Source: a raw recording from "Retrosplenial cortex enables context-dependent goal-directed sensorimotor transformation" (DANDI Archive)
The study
Thirsty head-fixed mice learn to lick for water within 1 s of a 3 ms deflection of one whisker, but only in one of two background noises, which alternate every 20 trials; licking after a 10 ms tone is always rewarded. The authors image the dorsal cortex or, in other sessions, aim light at single cortical sites.

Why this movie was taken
It is one of many sessions recorded to map cortical activity in both contexts; the excerpt was not chosen for its content. Awake female, left dorsal cortex through the skull, jRGECO1a (line inferred; brighter means more population calcium). One dF/F panel, anterior right, lateral up, midline at the bottom; top right corner is outside the brain. Brown noise (whisker rewarded): whisker deflection 2.9 s, first lick about 3.6 s, water; no-stimulus trials at 12.0 and 22.7 s, no lick response. Other movements are not listed. Approximate positions (x from left, y from top, %): whisker S1 36,42; S2 34,26; tongue/jaw S1 61,41; tongue/jaw M1 74,52; whisker M1/M2 70,81; retrosplenial 43,90. 200 frames, 0.15 s each (15 raw averaged), 27.8 µm pixels; smoothed, each pixel's 25th percentile subtracted, -1.9% black to +8.6% white. Single cells are not resolved; no haemodynamic, motion or bleaching correction was added, so blood volume and movement also alter brightness.

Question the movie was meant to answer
Where and when does cortical activity change around a rewarded whisker deflection and licking, and what happens in trials without a stimulus?

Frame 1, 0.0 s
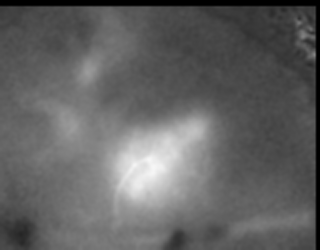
The dorsal cortex of an awake, thirsty mouse is already active before any listed stimulus, and the activity is concentrated in one territory. Neurons carrying jRGECO1a brighten as calcium enters during spiking, so each point sums many cells and their processes, including incoming axons if they are labelled. The strongest signal lies medial to whisker S1 and narrows anterolaterally toward tongue/jaw S1. By its position this is probably trunk and limb somatosensory cortex, perhaps with adjoining motor cortex, so a postural or limb movement may be driving it, though none is documented. Weaker foci lie near S2 and posterior to whisker S1, while tongue/jaw M1 and most of frontal cortex stay low. The fine curved line crossing the active patch is probably a vessel, where blood volume or movement adds to the signal.

In other work, a whisker deflection reaches contralateral S1 through brainstem and thalamus, then S2 and whisker motor cortex. Learned licking recruits tongue/jaw sensory and motor areas, with feedback from the tongue. In brown noise the deflection predicts water, so the test is whether whisker areas respond first and licking areas follow, and whether stimulus-free trials lack that sequence. Today's starting point shows that self-generated activity must be separated from both.

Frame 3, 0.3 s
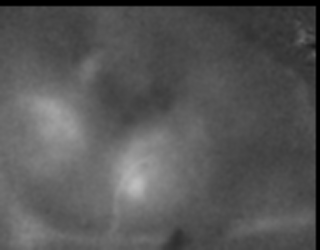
The limb and trunk burst is ending while posterior cortex becomes active, still more than 2 s before the whisker deflection. The somatosensory patch dims steeply over 0.3 s. Its anterolateral arm toward tongue/jaw S1 fades almost completely, leaving a small focus at the posteromedial end. Because jRGECO1a signal outlasts spiking, firing there probably dropped sharply, and the last focus may be a body-part representation that stayed active longer. Blood volume usually changes over seconds, so it is unlikely to explain this drop alone, though movement could contribute.

Neurons posterior to whisker S1, probably in visual or adjoining parietal cortex, brighten within the first 0.15 s and then hold, while the focus near S2 fades. This posterior rise could reflect a shift in arousal or visual input, or a spontaneous wave. The posteromedial corner, dark before, also rises, but it lies beside the large midline vessels, so blood or displacement is a likelier source there than firing. Whisker S1 shows no rise and tongue/jaw M1 stays low, so nothing resembles the expected whisker-to-lick sequence.

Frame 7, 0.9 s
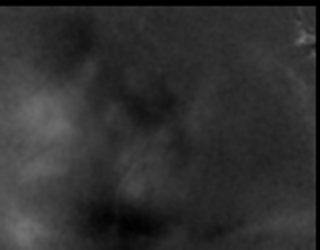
The limb and trunk burst winds down in two steps rather than one. Between 0.3 and 0.6 s its posteromedial core keeps fading, but the forelimb end brightens again by about half a percent while most other cortex dims, so the whole somatosensory patch stands out once more. Signal then drops steeply by 0.8 s and is nearly gone at 0.9 s. A second, small limb or postural movement could have briefly renewed firing at the forelimb end, with sensory feedback re-engaging the same body map, but no movement record confirms this and the change is small beside the first burst.

Visual or parietal cortex declines more slowly and stays the most active region, so the two territories are at least partly independent. The posteromedial corner dips and then recovers, while the strip around retrosplenial cortex ends very dark. Near the midline, blood in large vessels or brain movement could contribute, so darkness there need not mean inhibition. Whisker S1 and tongue/jaw M1 are low, leaving a quieter background 2 s before the deflection.

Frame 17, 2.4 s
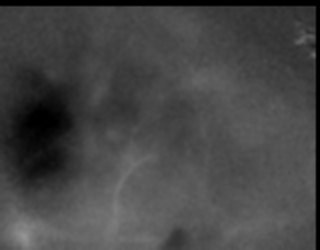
Visual or parietal cortex is cycling between high and low activity before any stimulus. Within one frame, at about 1.05 s, signal collapses from posterior cortex through to the retrosplenial border; it refills unevenly, recovers by about 2.0 s, then falls again to a deep trough at 2.4 s. Two steep falls about a second apart suggest that local populations are alternating between synchronous firing and near silence, as can happen in quiet wakefulness, though visual input or arousal could also drive this. The "slow decline" noted earlier was only the lead-in to a rapid drop.

Sensory cortex for the face joins in briefly. At 2.0 to 2.1 s small foci appear around whisker S1 and a broader one just anterolateral to tongue/jaw S1, and both fade by 2.4 s. Self-generated whisking or jaw movement is a plausible source, and shows that these areas can activate without the deflection. Limb cortex does not burst again. The diffuse rise elsewhere, with the vessel becoming clearer, may include blood volume or movement, so 0.5 s before the deflection the cortex is not at a uniform baseline.

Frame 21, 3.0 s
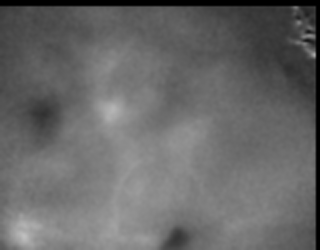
The whisker deflection has reached the cortex. Within about one frame of it, neurons in whisker S1 light up as a compact focus that was absent at 2.9 s. Its abrupt onset and small size fit one whisker's input arriving through the thalamus and spreading modestly beyond its barrel. A weaker patch brightens near S2 in the same frame, so their order cannot be resolved at 0.15 s. In other work, one-whisker deflection likewise first excites two foci, in S1 and S2 (PMC8285666).

An elongated patch just medial to tongue/jaw S1, probably limb or other body cortex, rises too, as does most of the dorsal surface. Whisker and tongue/jaw motor cortex share only this diffuse rise, with no clear focus, 0.6 s before the first lick. The broad component may be arousal or a startle-like movement; texture outside the brain also changes, so motion may contribute.

Beforehand, limb cortex rose weakly at 2.5 s and faded, while visual or parietal cortex recovered from its trough, first at its medial edge. That recovery began before the deflection, so it is not evoked.

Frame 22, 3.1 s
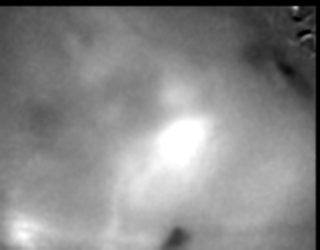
The mouse's body-sensory cortex now responds far more strongly than its whisker cortex. The elongated patch that was rising at 3.0 s, best placed medial to tongue/jaw S1, erupts within one frame past the display ceiling, with a weaker tail running posteromedially through limb and trunk cortex. By position its core is probably forelimb S1 and adjoining motor cortex. A forepaw or postural movement triggered by the deflection is a likely cause, combining motor drive with sensory feedback, though none is documented. Texture outside the brain changes more here than anywhere so far, which supports movement.

Whisker S1 no longer stands out, but mainly because the cortex around it has risen: its own signal has slipped only from about 4.8 to 4.1%. The patch near S2 is broader and still rising. Since jRGECO1a takes about 0.4 s to lose half its signal in mouse visual cortex (PMC4846379), a brief whisker volley followed by ordinary indicator decay would look like this, and nothing here requires local inhibition.

A smaller focus appears beside tongue/jaw S1, and frontal cortex rises broadly, including tongue/jaw M1 but without a sharp peak there. With the first lick still about 0.5 s away, tongue contact cannot explain this; jaw movement or lick preparation could.

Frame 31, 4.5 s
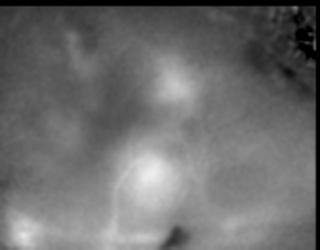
The mouse moves from the whisker response into licking, and its cortex shifts from one massive limb burst to separate mouth and body foci. By 3.3 s the forelimb burst has spread posteromedially through probable hindlimb and trunk cortex. Both ends exceed the display ceiling near the first lick at 3.6 s, so which is stronger cannot be told; as the burst subsides, its last peak, at 3.9 s, is at the forelimb end. It is much weaker by 4.2 s, then a compact posteromedial focus returns at 4.5 s, suggesting renewed trunk or hindlimb movement.

The focus beside tongue/jaw S1 strengthened before the lick and outlasts the limb burst, staying bright through 4.5 s. Jaw preparation may have started it, and tongue and water contact could sustain it. Tongue/jaw M1 shows no matching peak, and whisker S1 is dim; a small focus near S2 fades gradually.

A compact patch at the posterior edge, probably visual cortex, turns black within one frame at 3.9 s and is back by 4.4 s. Its rounded shape and abrupt onset resemble the pauses seen there before the stimulus, so a local pause is plausible, though tissue at the edge of view may also have moved.

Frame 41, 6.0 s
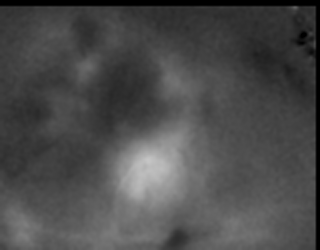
Mouth and limb cortex now take turns, suggesting bouts of licking or jaw movement interleaved with body movements. At 5.0 s the probable hindlimb and trunk focus flares and extends anterolaterally toward forelimb cortex, just as the focus beside tongue/jaw S1 nearly vanishes. By 5.6 to 5.7 s the mouth focus has recovered while limb cortex is weak; at 6.0 s limb cortex strengthens and the mouth focus fades again, though this second limb rise is smaller. Individual licks, at several per second in other mouse work, are too fast for 0.15 s frames, so these swings could only mark bouts or pauses.

The posteromedial corner dims at 5.0 and 6.0 s too, when texture outside the brain also softens. Brain displacement during body movement may therefore contribute to the alternation.

Whisker S1 and the cortex just anterior to it become the darkest lateral territory. Low firing is possible, but so is delayed blood-volume absorption. Tongue/jaw M1 still forms no focus.

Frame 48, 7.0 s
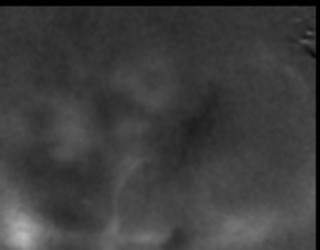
Body and mouth cortex now fall quiet together, about 3.4 s after the first lick. Limb and trunk cortex stays active until 6.3 s, contracts to a posterior core by 6.6 s and is nearly silent at 7.0 s, probably as a movement ends. The focus beside tongue/jaw S1 is gone by about 6.2 s and does not return, so the mouth and limb alternation proposed earlier was not a lasting pattern. Licking may have paused, but no lick times confirm this.

A compact focus just posterior to S2 outlasts the mouth signal, then fades by 7.0 s, while a weak patch persists posterior to whisker S1. Whisker S1 loses its darkness between 6.2 and 6.6 s, rather fast for blood volume alone, so firing may have recovered or the brain shifted.

The posteromedial corner brightens against the general decline. The curved line stays visible without the burst, which supports a vessel; tissue displacement or vascular change could also contribute to the signal at the corner and midline.

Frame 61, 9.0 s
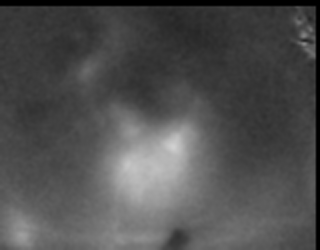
With licking probably paused, the cortex goes through a brief regional silence and then produces another limb and trunk burst with no listed stimulus. By 7.7 s a trough runs from just posterior to S2, behind whisker S1, into trunk and limb cortex, while visual or parietal cortex and tongue/jaw S1 are active beside it. It has partly filled by 8.1 s, as posterior and posteromedial activity expands. This speed and local extent fit a population pausing together, as in quiet wakefulness, better than blood volume.

Activity is more diffuse at 8.4 s, then fades, leaving a focus at tongue/jaw S1 at 8.7 s. This one lies roughly half a millimetre anterior to the focus that lit during licking, so a different part of the face map, perhaps jaw or snout, is probably active and licking need not have resumed.

At 9.0 s probable forelimb and hindlimb or trunk cortex ignite together, with a small focus posterior to S2, while mouth cortex is quiet. Texture outside the brain changes sharply, supporting a body movement but adding possible motion artefact. Such bursts clearly do not require a whisker deflection.

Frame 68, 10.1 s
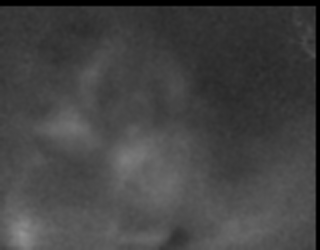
The limb and trunk burst peaks and shuts down within about half a second, again without a listed stimulus. Probable forelimb and hindlimb or trunk cortex is brightest at 9.2 s, while weaker arms reach whisker S1 and tongue/jaw S1, suggesting that whisker and mouth circuits are briefly drawn into the same movement. By 9.6 s most of the signal is gone. A weak plateau then shrinks to a posterior core by 10.1 s, from lingering indicator signal or continued low firing, perhaps during a held posture.

Cortex posterior to whisker S1, probably visual or parietal, becomes active as the burst falls and forms a distinct focus by 10.1 s. That lag could reflect visual input or arousal after movement, or a spontaneous wave. A small focus at or just anterior to whisker S1 appears at 9.8 s and fades by 10.1 s, so whisker cortex can activate without a deflection, perhaps through whisking. Tongue/jaw M1 stays quiet, and the posteromedial corner persists independently of the burst.

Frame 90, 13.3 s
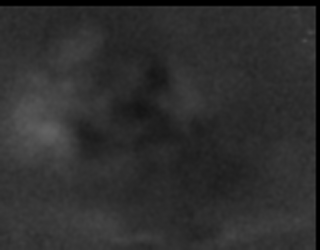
The cortex passes through the first no-stimulus trial, at 12.0 s, without the rewarded sequence of whisker focus, massive limb burst and sustained mouth activity, but it is not silent. Limb and trunk cortex had already brightened at 10.5, 10.8 and 11.4 s, and tongue/jaw S1 formed a focus by 10.8 s that weakened by 11.6 s. The limb brightening at 12.0 to 12.3 s, peaking near 12.15 s, is no larger than the 10.5 and 10.8 s ones, so it is probably another small spontaneous movement rather than a response to the trial; texture outside the brain changes with it. Limb cortex becomes a trough by 12.8 s, as a compact focus just anterior to whisker S1 appears beside renewed tongue/jaw S1 activity. Because no lick response was scored, activity in face-sensory cortex alone cannot identify licking; spontaneous whisking, snout or jaw movement is a plausible source.

By 13.3 s most of the dorsal surface dims, deepest around whisker S1 and anterior to it, while probable visual or parietal cortex stays active. A shared drop in firing as arousal falls could explain this, but the vessel line and the persistent posteromedial corner fade too, so blood volume or movement may contribute.

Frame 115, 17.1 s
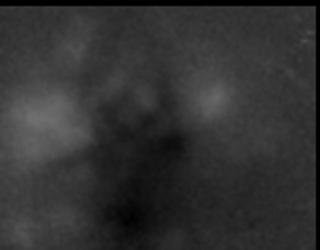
Limb and trunk cortex bursts twice with no listed stimulus, at 14.7 to 14.9 s and more strongly at 16.1 to 16.2 s, while visual or parietal cortex swings between high and low activity around them. Visual or parietal signal rises by 14.0 s, fades by 14.6 s, is low through the first limb burst, returns by 15.3 s, peaks near 15.9 s and collapses as the second burst peaks. A partial return follows by 17.1 s. Both bursts last about 0.3 s and coincide with changed texture outside the brain, so brief limb or postural movements with sensory feedback are likely. That visual or parietal cortex is low at each peak may mean the two territories are driven in turn, but two cases cannot show a coupling.

Before this, at 13.7 to 14.1 s, whisker S1 and tongue/jaw S1 light up together while limb cortex is a trough. Whisker S1 therefore forms a focus near the deflection site with no listed stimulus, probably from whisking with snout or jaw movement. A compact trough sits in probable forelimb cortex at 16.5 s, just after its burst, as if firing paused there. A focus anterolateral to tongue/jaw S1 is present at 17.1 s without whisker S1, as a trough extends from limb to retrosplenial cortex, where blood volume may contribute. The 13.3 s dimming was brief, so a sustained fall in arousal is unlikely.

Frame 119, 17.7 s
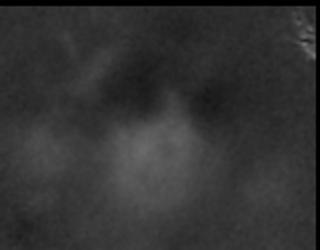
Limb and trunk cortex switches from near silence to broad activity as visual or parietal cortex and tongue/jaw S1 quieten, again with no listed stimulus. Visual or parietal activity peaks at 17.2 s and weakens to a small posterior focus by 17.7 s, another swing of its pre-existing cycle. The retrosplenial end of the trough fills within about 0.15 s, too fast for the blood-volume contribution suggested earlier; a pause in firing or movement fits better.

At 17.6 s a narrow strip just medial to whisker S1 lights up, and by 17.7 s activity has spread medially across probable limb and trunk cortex. The strip precedes the sharp texture change outside the brain by one frame, so motor drive or a small initial movement may have come first, with sensory feedback later. This response is dimmer than the bursts at 3.1, 9.0 and 16.2 s. The focus at tongue/jaw S1 is gone by 17.6 s and the area is now dark, as is cortex around whisker S1, so licking or whisking is an unlikely driver.

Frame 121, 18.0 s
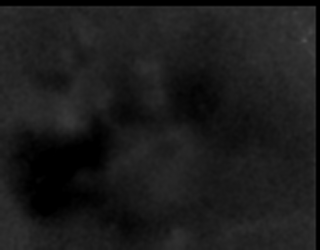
Visual or parietal cortex now falls almost silent as the limb and trunk response ends. A small posterior focus lasts through 17.9 s and collapses to the display floor within the next frame.

A dark strip appears along retrosplenial cortex at 17.9 s, just before this collapse, and partly refills near the midline as the visual or parietal trough opens. A pause in firing may therefore have moved laterally, although 0.15 s frames cannot exclude separate pauses. The trough's sharp lateral edge, beside a small active focus posterior to whisker S1, fits a local population falling silent together. Because jRGECO1a clears slowly, with a half-decay near 0.4 s in mouse visual cortex (PMC4846379), so abrupt a drop may also include movement.

Limb and trunk cortex dims over both frames to a faint plateau as texture outside the brain softens, consistent with a brief movement ending. Tongue/jaw S1 stays dark, giving no sign of licking.

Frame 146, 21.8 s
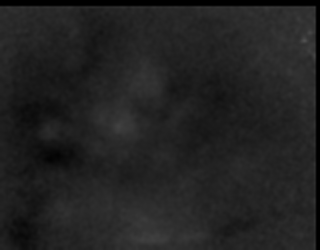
Posterior cortex continues its local pauses and rebounds, with one modest limb and trunk response among them. By 18.6 s the visual or parietal trough has shrunk to a remnant while cortex just lateral to it is active, and cortex posterior to S2, probably auditory, flares at 18.8 s. Limb and trunk cortex brightens at 18.9 to 19.1 s as texture outside the brain changes, so a small body movement is likely. At 20.6 s a compact, rounded population posteromedial to whisker S1 falls nearly silent; by 21.1 s the same patch is the brightest in the field, with new troughs on either side, and by 21.8 s it has faded. This fits neurons pausing together and then firing synchronously as the pause ends, as in quiet wakefulness. So fast a reversal in one place argues against blood volume.

At 19.2 s, just after the limb response, retrosplenial, whisker and limb cortex dim together while visual or parietal cortex is largely refilled, so the medial-to-lateral spread proposed earlier is not a fixed route.

Sensory face cortex activates intermittently: a focus beside tongue/jaw S1 at 18.6 and 19.8 s, then weak foci around whisker S1 at 21.8 s, probably from small self-generated movements. The second no-stimulus trial will therefore also begin from a changing baseline.

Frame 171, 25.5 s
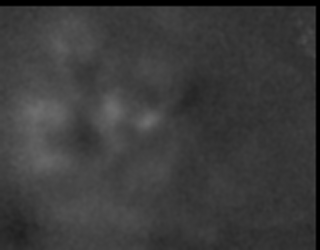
The second no-stimulus trial, at 22.7 s, lacks the rewarded sequence but falls amid strong spontaneous activity. Posterior activity was already rising at 22.4 s and peaks near 22.8 s, when foci also appear at the edge of whisker S1 and anterolateral to tongue/jaw S1; both face foci had begun to brighten by the frame in which the trial starts, and the anterior one is gone by 23.0 s. Limb and trunk cortex then bursts at 23.1 to 23.3 s, about as strongly as at 16.2 s, and more weakly at 24.0 s, with changed texture outside the brain each time. Body movements are likely. No mouth focus forms where the licking focus had been, consistent with no lick response. Cortex just anterior to whisker S1 at 23.7 s comes too late for a trial-locked whisker response; self-generated whisking is plausible.

Trunk, retrosplenial and adjoining posterior cortex falls to the display floor at 23.6 s, soon after the limb burst. The largest pause so far follows at 24.9 s, from behind whisker S1 to the retrosplenial border, while a focus posterior to S2 stays active. It half refills, falls again at 25.2 s and rebounds by 25.4 s. Such confinement and speed fit populations pausing and restarting together better than blood volume. The clipped display exaggerates the edge, and local movement or lighting cannot be excluded. Face cortex stays active through the second pause, and by 25.5 s whisker S1 and cortex anteromedial to it form compact foci, again without a deflection.

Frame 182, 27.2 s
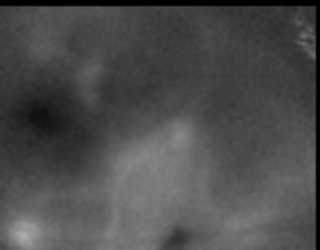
Limb and trunk cortex becomes broadly active again with no listed stimulus, weakly at 25.7 s and then more strongly at 27.2 s, while visual or parietal cortex is still recovering from another pause. The posterior rebound was short-lived: its signal fades by 26.1 s, reaches a deep trough by 26.4 s and has only partly refilled at 27.2 s. As it falls, cortex posterior to S2, probably auditory or temporal association cortex, flares, peaking near 26.1 s, and stays bright through 26.6 s, so neighbouring areas are pausing and firing separately. Continuous noise or spontaneous firing could contribute, but no tone is listed. Retrosplenial cortex drops out at 26.4 s and refills within 0.3 s, faster than blood volume would normally change.

Cortex just anterior to whisker S1 rises at 26.1 s, then a brief focus at tongue/jaw S1 accompanies a diffuse rise at 26.9 s, perhaps from facial movement. By 27.2 s a small probable forelimb focus caps activity reaching the midline. Changing texture outside the brain supports body movement, but the visible vessel and bright posteromedial corner warn of displacement artefact.

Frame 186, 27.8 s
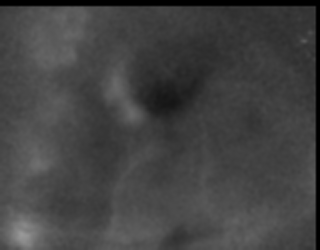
Limb and trunk cortex shuts down while a local pause takes hold in face-related sensory cortex. The forelimb focus and the activity behind it fade at 27.3 s and are largely gone by 27.4 s, as texture outside the brain softens, consistent with a brief movement ending. The vessel line remains visible without the burst.

A trough opens around tongue/jaw S1 at 27.4 s, then extends posteriorly, and by 27.8 s its deepest part lies between tongue/jaw and whisker S1. Neurons at whisker S1 form a bright crescent along its edge, prefigured by a faint strip at 27.6 s. Because this firing lies ahead of the trough, a small wave of activity followed by silence is possible; self-generated whisking could also drive it. No deflection or lick is listed.

Visual or parietal cortex finishes refilling its older trough by 27.6 s, and cortex posterior to S2 brightens again. Such pauses are therefore not confined to posterior cortex, although residual movement may contribute.

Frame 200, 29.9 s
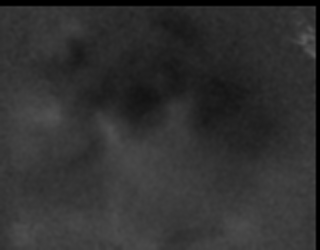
Face-related sensory cortex rebounds from its pause, a broad limb and trunk response follows, and posterior cortex then falls into another deep pause, still with no listed stimulus. By 28.1 s the crescent at whisker S1 has gone and the trough has mostly refilled, while a mild visual or parietal trough opens. At 28.5 s the face cortex between whisker and tongue/jaw S1 is modestly active. This favours a local pause and rebound over the travelling wave suggested earlier. By 28.8 s activity spans this area and probable limb and trunk cortex, as texture outside the brain changes and the posteromedial corner darkens. A body movement is likely, with some displacement artefact.

One frame later, near 29.0 s, visual or parietal cortex collapses to the display floor with a sharp edge behind whisker S1. It has rebounded by 29.3 s, as cortex posterior to S2, probably auditory, flares. Two further visual or parietal troughs at 29.6 s refill by 29.9 s, when cortex around whisker S1, tongue/jaw S1 and tongue/jaw M1 dims instead, perhaps with movement contributing.

Across the recording, limb bursts, posterior pauses and face foci recur without stimuli. Only the rewarded deflection produced the sequence of whisker focus, massive limb burst and prolonged mouth activity, but one such trial cannot establish a rule.

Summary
In an awake mouse, dorsal cortex combines sensory input, movement-related activity and its own ongoing dynamics. Calcium enters spiking neurons, so jRGECO1a reports population firing, mixed here with blood volume and motion. Before any stimulus, probable limb and trunk cortex was strongly active at 0.0 s and faded by 0.9 s, with a small re-brightening of its forelimb end near 0.6 s, while visual or parietal cortex collapsed at 1.05 s and again at 2.4 s. After the 2.9 s deflection, neurons in whisker S1 formed a brief focus at 3.0 s. At 3.1 s probable forelimb cortex, with adjoining motor cortex, fired far more strongly, and by 3.3 s the burst included hindlimb and trunk cortex. A focus beside tongue/jaw S1 began before the first lick at about 3.6 s and lasted beyond 4.5 s; mouth and limb cortex then alternated before quietening by 7.0 s. Limb cortex became active again without listed stimuli, most clearly at 9.0, 14.8, 16.2, 17.7, 23.2 and 27.2 s and more weakly at other times, probably with body movements, because texture outside the brain changed too. Posterior cortex repeatedly paused and rebounded, notably at 18.0, 20.6, 23.6, 24.9 and 29.0 s.

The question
The movie answers this partly. After the deflection, activity appears in whisker S1 and weakly near S2 (3.0 s), then massively in probable forelimb cortex with a focus beside tongue/jaw S1 (3.1 s), before the first lick; mouth activity outlasts it (4.5 s). Tongue/jaw M1 rises only diffusely. The stimulus-free trials at 12.0 and 22.7 s lack this sequence but are not quiet. Around the first, limb cortex brightens (12.15 s) no more than it had at 10.5 and 10.8 s, and face foci follow (12.8 s). Around the second, posterior activity is already rising (22.4 s), face foci peak at 22.8 s and limb cortex bursts at 23.2 s, without sustained activity at the mouth focus seen during licking. Because single areas activate at other times too, nothing marks these as responses to the trial. One rewarded trial, 0.15 s frames and unmeasured movement cannot separate sensation, lick preparation and other movement, and only one noise context is shown.

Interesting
1. Limb cortex outshines whisker S1 within about 0.2 s of the deflection. In another session of this mouse, a rewarded deflection and a rewarded tone were each followed by a similar limb and mouth response, whereas an unrewarded deflection without a lick gave a weaker whisker focus and little limb signal. The burst may therefore accompany the decision to lick, or the movement around it, more than the touch itself, and simple startle is less likely. I am confident of the response but not its cause, since each comparison is one trial. Limb video or EMG, compared between contexts and in naive mice, would test this.

2. Visual or parietal cortex falls silent and rebounds locally, with sharp edges (18.0, 24.9, 29.0 s) and one patch reversing within about 0.6 s (20.6 to 21.1 s). Populations may be pausing together, as cortex does in the up and down states of quiet wakefulness (PMC5444901). A calcium-insensitive recording from another mouse showed changes along vessels, the midline and the brain's edge but no such compact troughs, which favours calcium over blood or motion. I am moderately sure; display clipping exaggerates the edges, and that mouse did not lick. Simultaneous electrode recordings and pupil tracking would test it; trial sorting could show whether pauses affect detection.

3. The focus beside tongue/jaw S1 rises about 0.5 s before the first lick, so tongue contact cannot start it. It could reflect jaw movement or motor preparation. It sits roughly half a millimetre posterior to the face foci that appear without listed licking (8.7, 10.8, 12.9 s), so different parts of the face map may be involved. I am moderately sure of the timing and unsure of its meaning. High-speed jaw video and faster imaging, aligned to lick onset across hit and miss trials, would separate these.

